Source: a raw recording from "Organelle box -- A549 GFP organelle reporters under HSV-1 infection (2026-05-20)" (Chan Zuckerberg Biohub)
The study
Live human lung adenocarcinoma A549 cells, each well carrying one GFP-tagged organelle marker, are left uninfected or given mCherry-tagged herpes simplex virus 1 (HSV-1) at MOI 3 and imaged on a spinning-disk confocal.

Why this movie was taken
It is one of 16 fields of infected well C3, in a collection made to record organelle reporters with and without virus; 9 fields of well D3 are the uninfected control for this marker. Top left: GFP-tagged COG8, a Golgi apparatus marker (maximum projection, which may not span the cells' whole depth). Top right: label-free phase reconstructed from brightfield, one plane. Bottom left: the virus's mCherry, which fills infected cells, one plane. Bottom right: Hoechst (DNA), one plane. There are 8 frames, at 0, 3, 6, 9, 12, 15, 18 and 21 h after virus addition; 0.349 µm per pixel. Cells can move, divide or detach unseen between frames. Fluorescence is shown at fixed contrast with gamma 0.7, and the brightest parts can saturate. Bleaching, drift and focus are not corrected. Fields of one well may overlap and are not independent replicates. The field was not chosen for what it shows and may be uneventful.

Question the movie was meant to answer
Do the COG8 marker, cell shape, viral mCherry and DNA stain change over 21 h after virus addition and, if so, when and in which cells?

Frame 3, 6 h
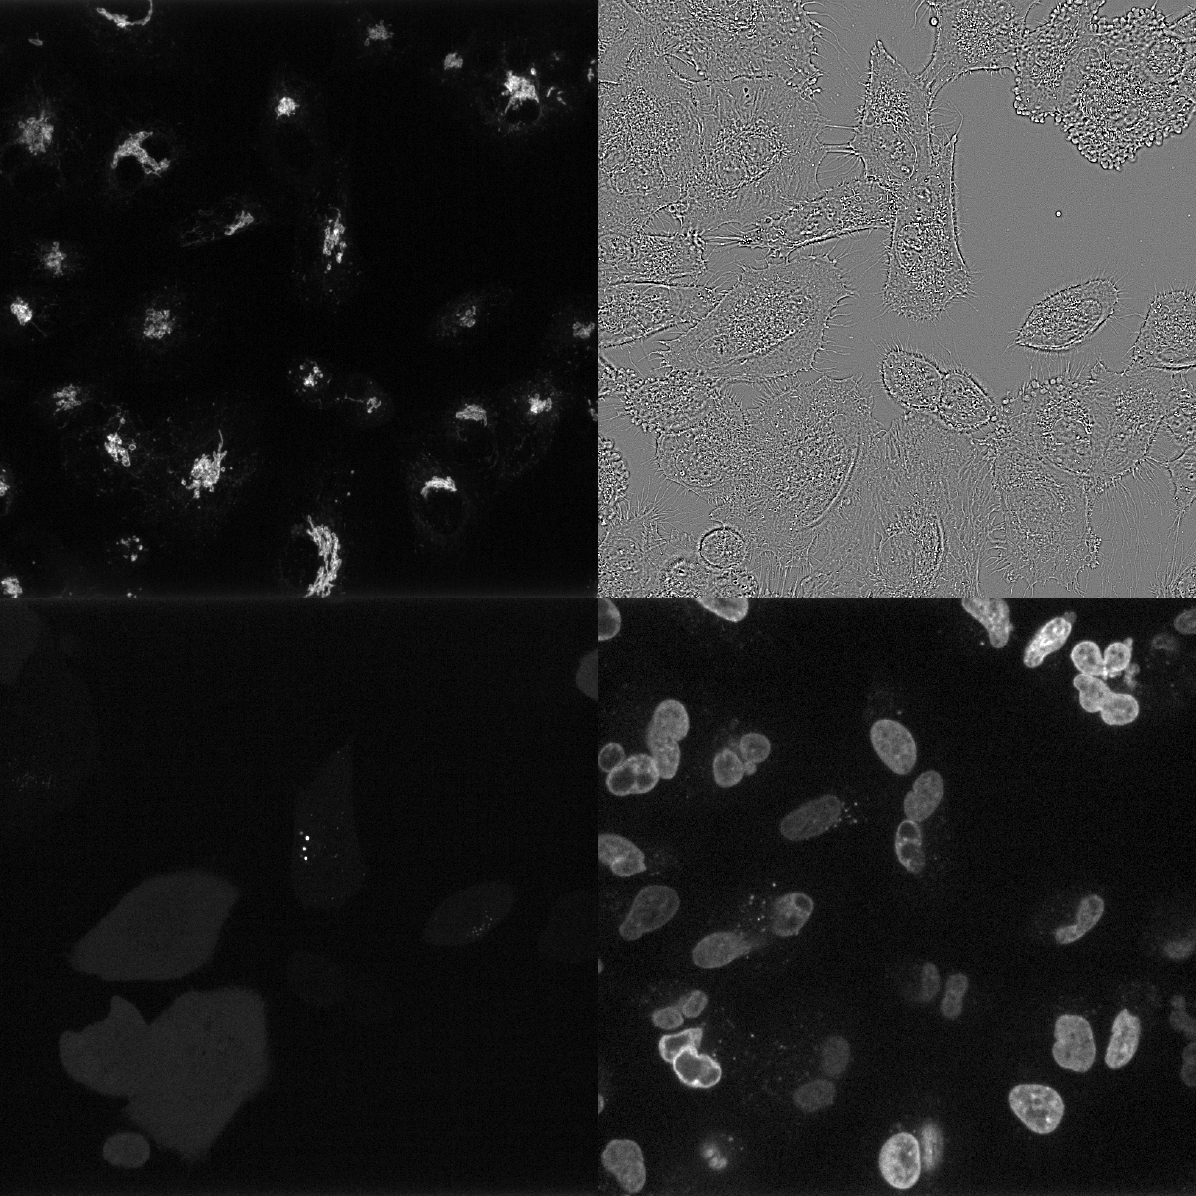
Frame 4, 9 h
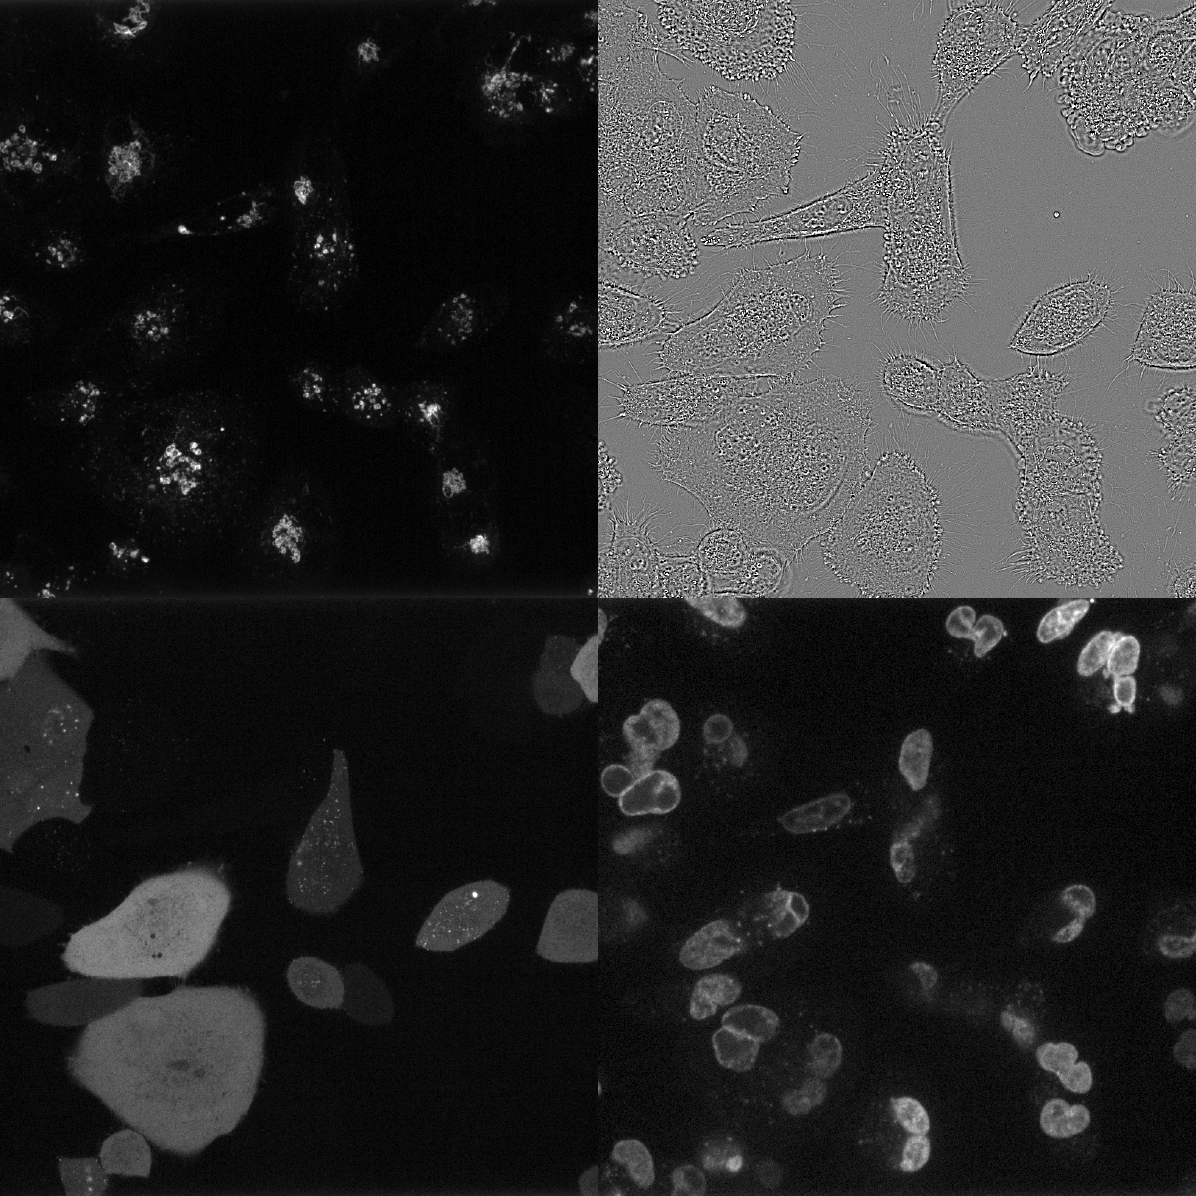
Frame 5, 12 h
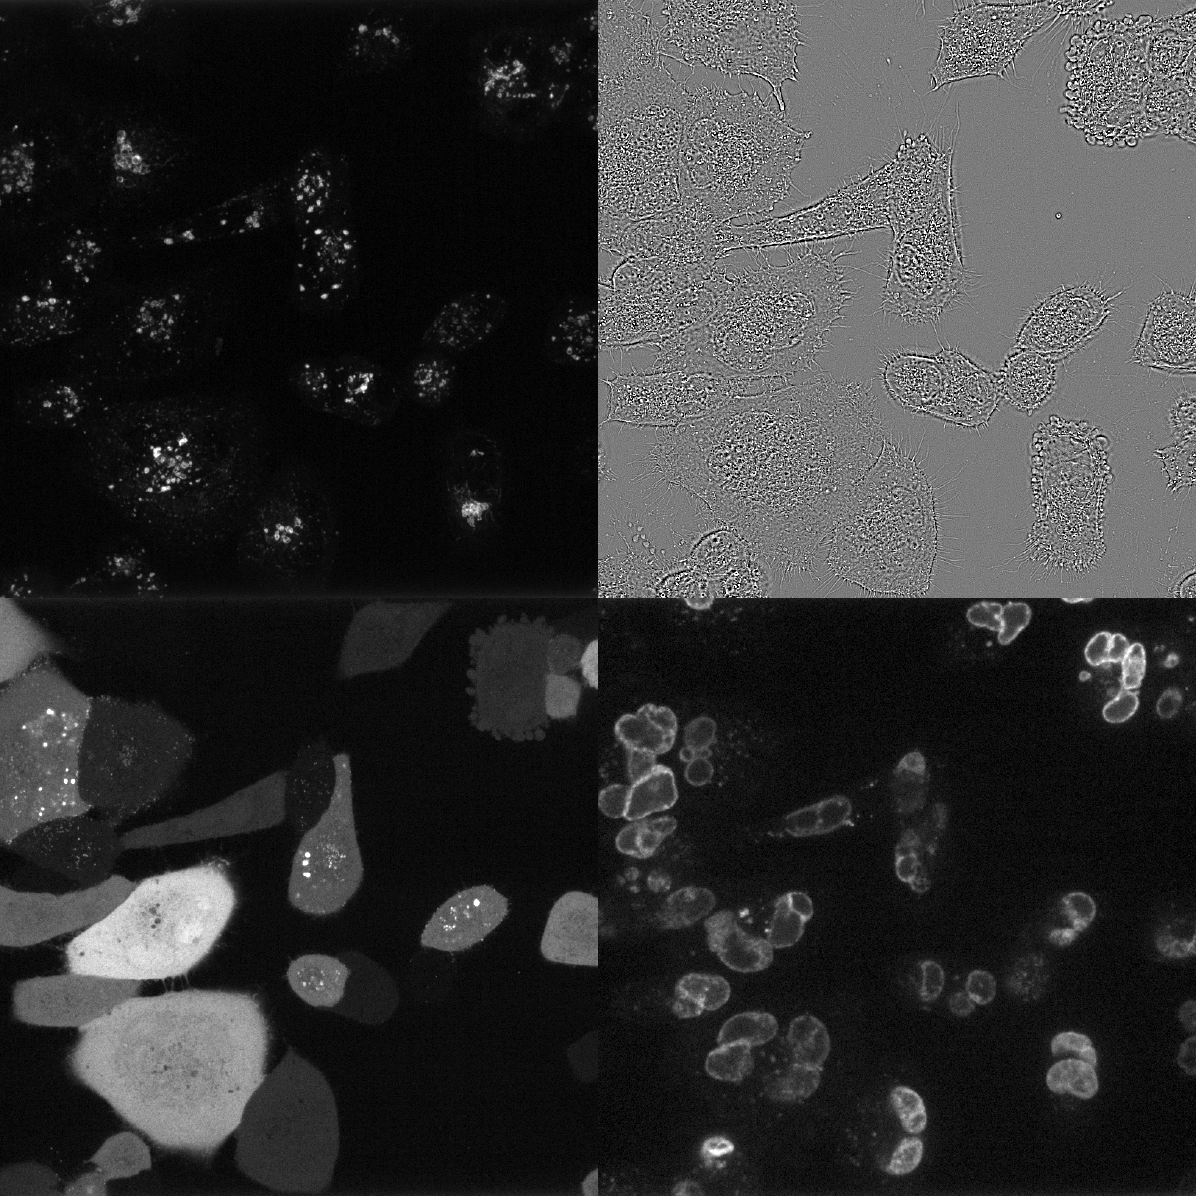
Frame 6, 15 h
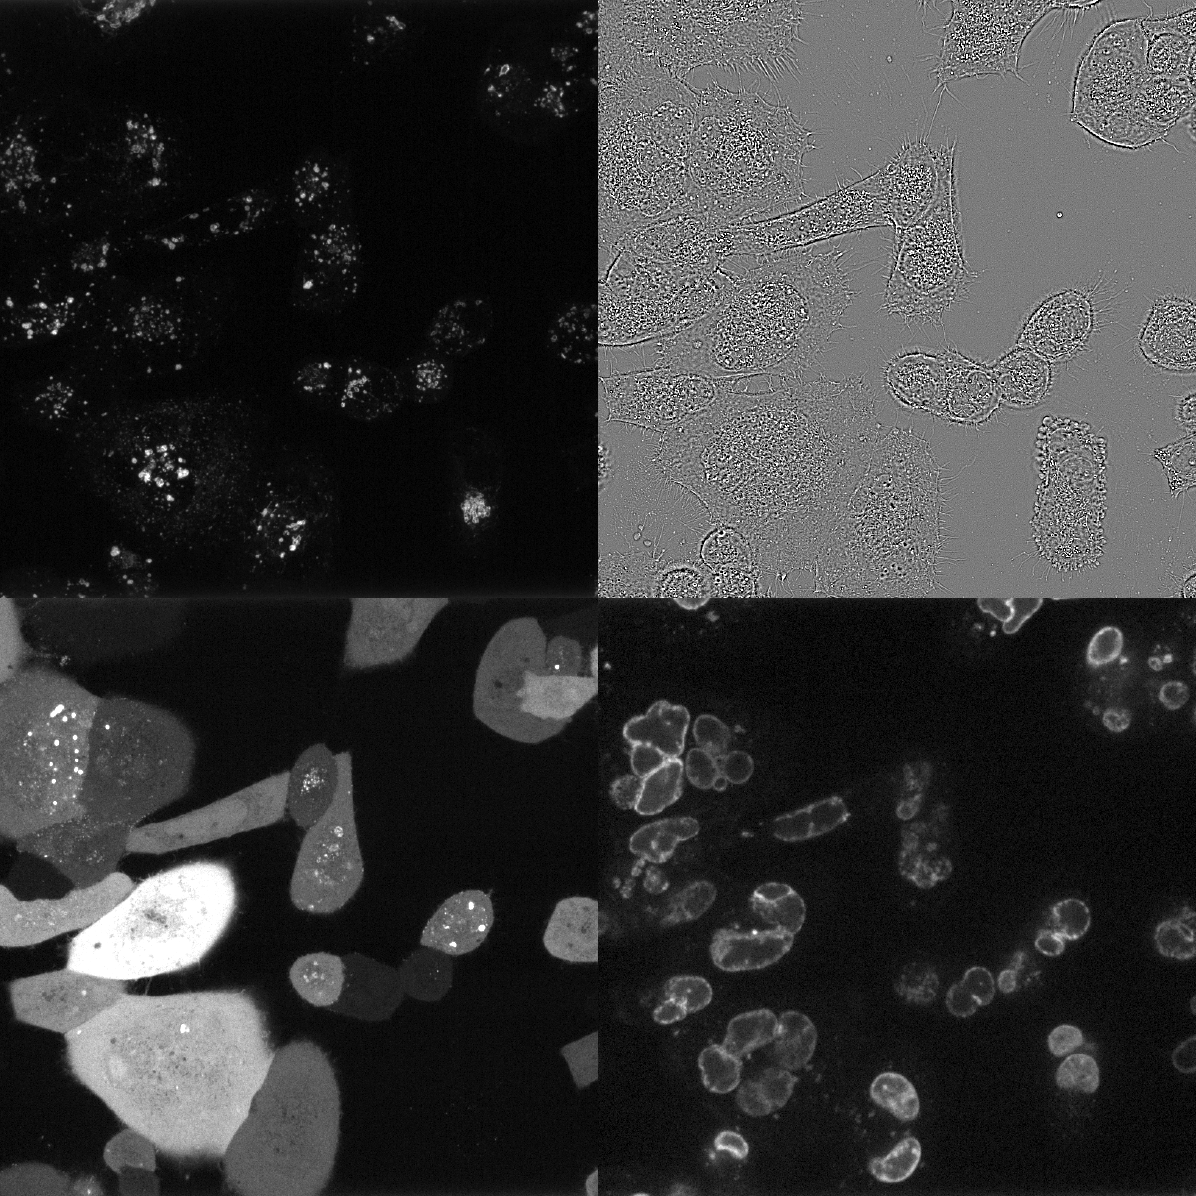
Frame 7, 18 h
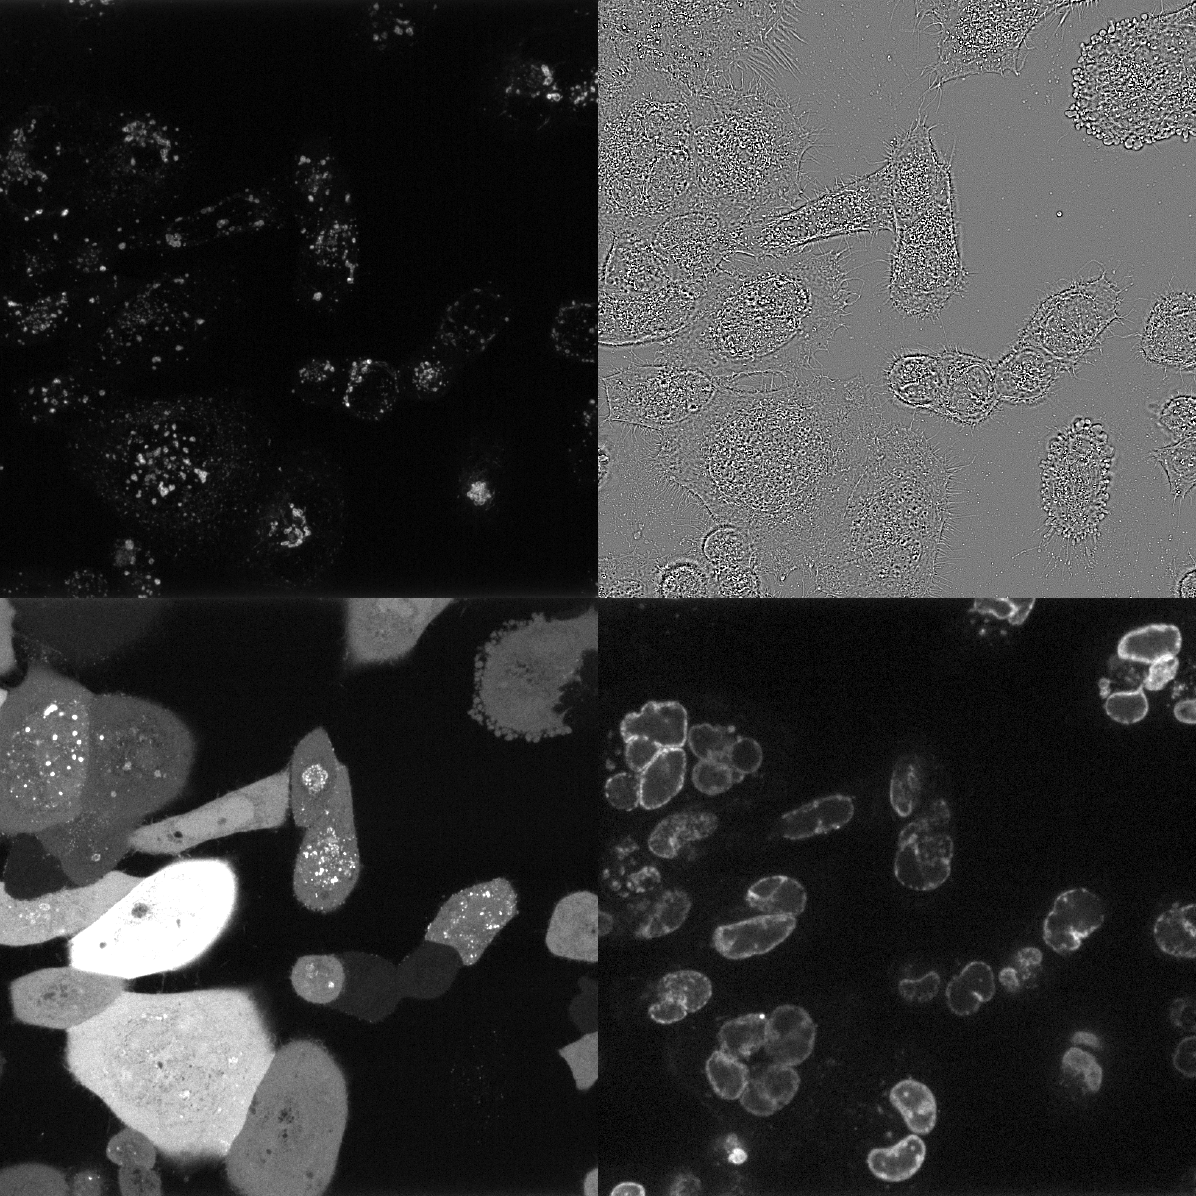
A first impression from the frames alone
Probable early syncytium: mCherry evens out across a former border and four nuclei gather into a rosette. Frames: at 3 h very faint mCherry fills one cell and stops at its neighbour. At 6 h the level is even across one outline holding both nuclear pairs. The pairs then gather (about 25 to 16 to 13 µm mean distance from their common centre at 6, 9 and 12 h) and stay packed to 21 h, while the two COG8 clusters become one field. Known: HSV-1 glycoproteins can drive cell fusion, and dynein can gather nuclei in syncytia. Inference: fusion happened between 3 and 6 h, early for newly made viral glycoproteins, so glycoproteins from incoming virions may have contributed. Sharp mCherry steps at nearly all other borders make selective fusion of this pair unexplained. Independent expression to the same level, or overlap, is not excluded.

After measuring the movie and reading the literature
Two herpes-infected lung cells probably fuse by 6-9 hours
In a dish given herpes virus, two neighbouring lung cells very probably became one cell with four nuclei that then drew together, and one other pair in the same well showed a comparably clear merger.

The decisive tests (membrane label, dye mixing, z-stacks, fusion-null virus, dynein block) cannot be run on these eight frames, so what follows is about a marker, nuclei and Golgi; membrane fusion is inferred and its cause untested.

In this one pair, at 3 h viral mCherry fills the left cell (10 units) and is near zero in the right (0.3-1.3). At 6 h it is 116-129 across one notched outline with no step at the neck and no border in phase by eye. The COG8 clusters are still two at 6 h and one field at 9 h. The four nuclei close from 24.5 µm mean distance at 6 h to 15.7 at 9 h and 12.0 at 12 h. The observation is confirmed.

Does evenness mean a shared cytoplasm? Against it, a nearby cell rose from nothing at 3 h to 81 by 6 h by itself. For it, only 24 of 422 region pairs match within 11% at 9 h, and of about 13 stepped contacts seen by eye at 9 h, 1 evened by 12 h. That one, in C_3_11, is the best support: a dim cell (about 170) beside a bright one (about 600) becomes one outline with three nuclei at 1200-1500, and the dim side rises 7.8-fold while eleven other positive boxes rise 1.5- to 5.4-fold. So two pairs in four infected fields passed from unequal to even. Four more mergers are only probable (main top left, two in C_3_11, one in C_3_3). C_3_2 gave none. Two uninfected fields gave none by eye to 21 h, but lack a border marker. All infected fields share one well.

Could the images have made it? mCherry and Hoechst are single planes, so they are not projection effects, though overlap within the section is possible. COG8 is a maximum projection, so Golgi 'union' could be overlap in depth; it is supporting evidence only. Gamma was inverted; there is no clipping here at 3-9 h.

Fusion is thus very probable (88% by 9 h, 80% by 6 h). 'Selective' fusion of this pair is not supported; incoming glycoproteins and dynein are untested. The left nuclear pair itself appeared between 0 and 3 h, by division or earlier fusion.

The record reports none of this. HSV-1 fusion is long known; the nearest paper opened shows virions fusing CHO-nectin-2 cells within 3 h (PMC1779275). The strain here is unstated, and a syncytial variant would be an ordinary reason. What remains new is a live A549 example with an order of events.

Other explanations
1. Independent expression to the same level in two abutting cells: about 9% at 9 h, more at 6 h. For: the top cell reached 81 from nothing in 3 h; Golgi clusters are still apart at 6 h. Against: match within 12% is uncommon, no border in phase, later Golgi union and nuclear gathering.
2. Overlap, or one cell over or under the other: about 3%. Against: one convex even outline for 12 h; overlaps elsewhere show intensity steps (C_3_3, 9-12 h).
3. Division products or failed cytokinesis: under 2% for the left-right merger (well separated, each with its own Golgi at 0-3 h), but a live option for the LEFT pair.

Cause: fusion by incoming virions versus newly made glycoproteins is untested; mCherry at 3 h shows viral gene expression had begun in the left cell. My guess is 20-25% that virions contributed, with no measurement behind it. A virus effect is itself inferred from 0 of 2 uninfected fields, a weak control.

'Selective fusion of this pair': not supported, since one other clear and four probable mergers are seen in the four infected fields, including the main field's top left.

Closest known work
Nearest opened: PMC1779275. HSV-1 ANG path virions (MOI 50, cycloheximide) fuse about 27% of CHO-nectin-2 cells by 3 h, visible from 30-45 min. Same: HSV-1 fusion within the first hours. Differs: CHO cells, syncytial strain, high MOI, fixed Giemsa stain, no organelles.
PMC5962101 (passages opened): wild-type HSV-1 with salubrinal, and syncytial mutants, fuse Vero cells at 12-24 h. Differs: late fixed endpoints.
PMC13556964 (part opened): review; gB, gK, UL20, UL24 mutations give syncytia and such mutants are easily isolated in vitro.
Abstract only, not opened: PMC12499918 (HSV-1 evolving to syncytial plaques in Vero).
Left as new: a live A549 example in which cytoplasmic marker evens by 6 h and Golgi and nuclei gather by 9-12 h. Not found in ten title/abstract searches, which is weak evidence of absence.

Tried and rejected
- Automatic nuclear splitting at 15-21 h merged the rosette: no late distances claimed.
- Hoechst equalisation as proof: rejected. Left/right brightness converges by 9 h in this cell, but C_3_11 did not show it cleanly (323/495 at 6 h, 386/480 at 9 h; one 12 h point missed the nucleus), and focus confounds it.
- Nuclear clusters alone as evidence: rejected, because lobed and clustered nuclei also occur uninfected (e.g. D_3_0 at 12 h).
- The main top cell (two nuclei, one Golgi at 6 h) is ambiguous and not counted.
- C_3_2 lower-left neighbours kept their border 6-21 h: not fusion.
- My first draft's '3 of 3 other fields' was too broad and is withdrawn.

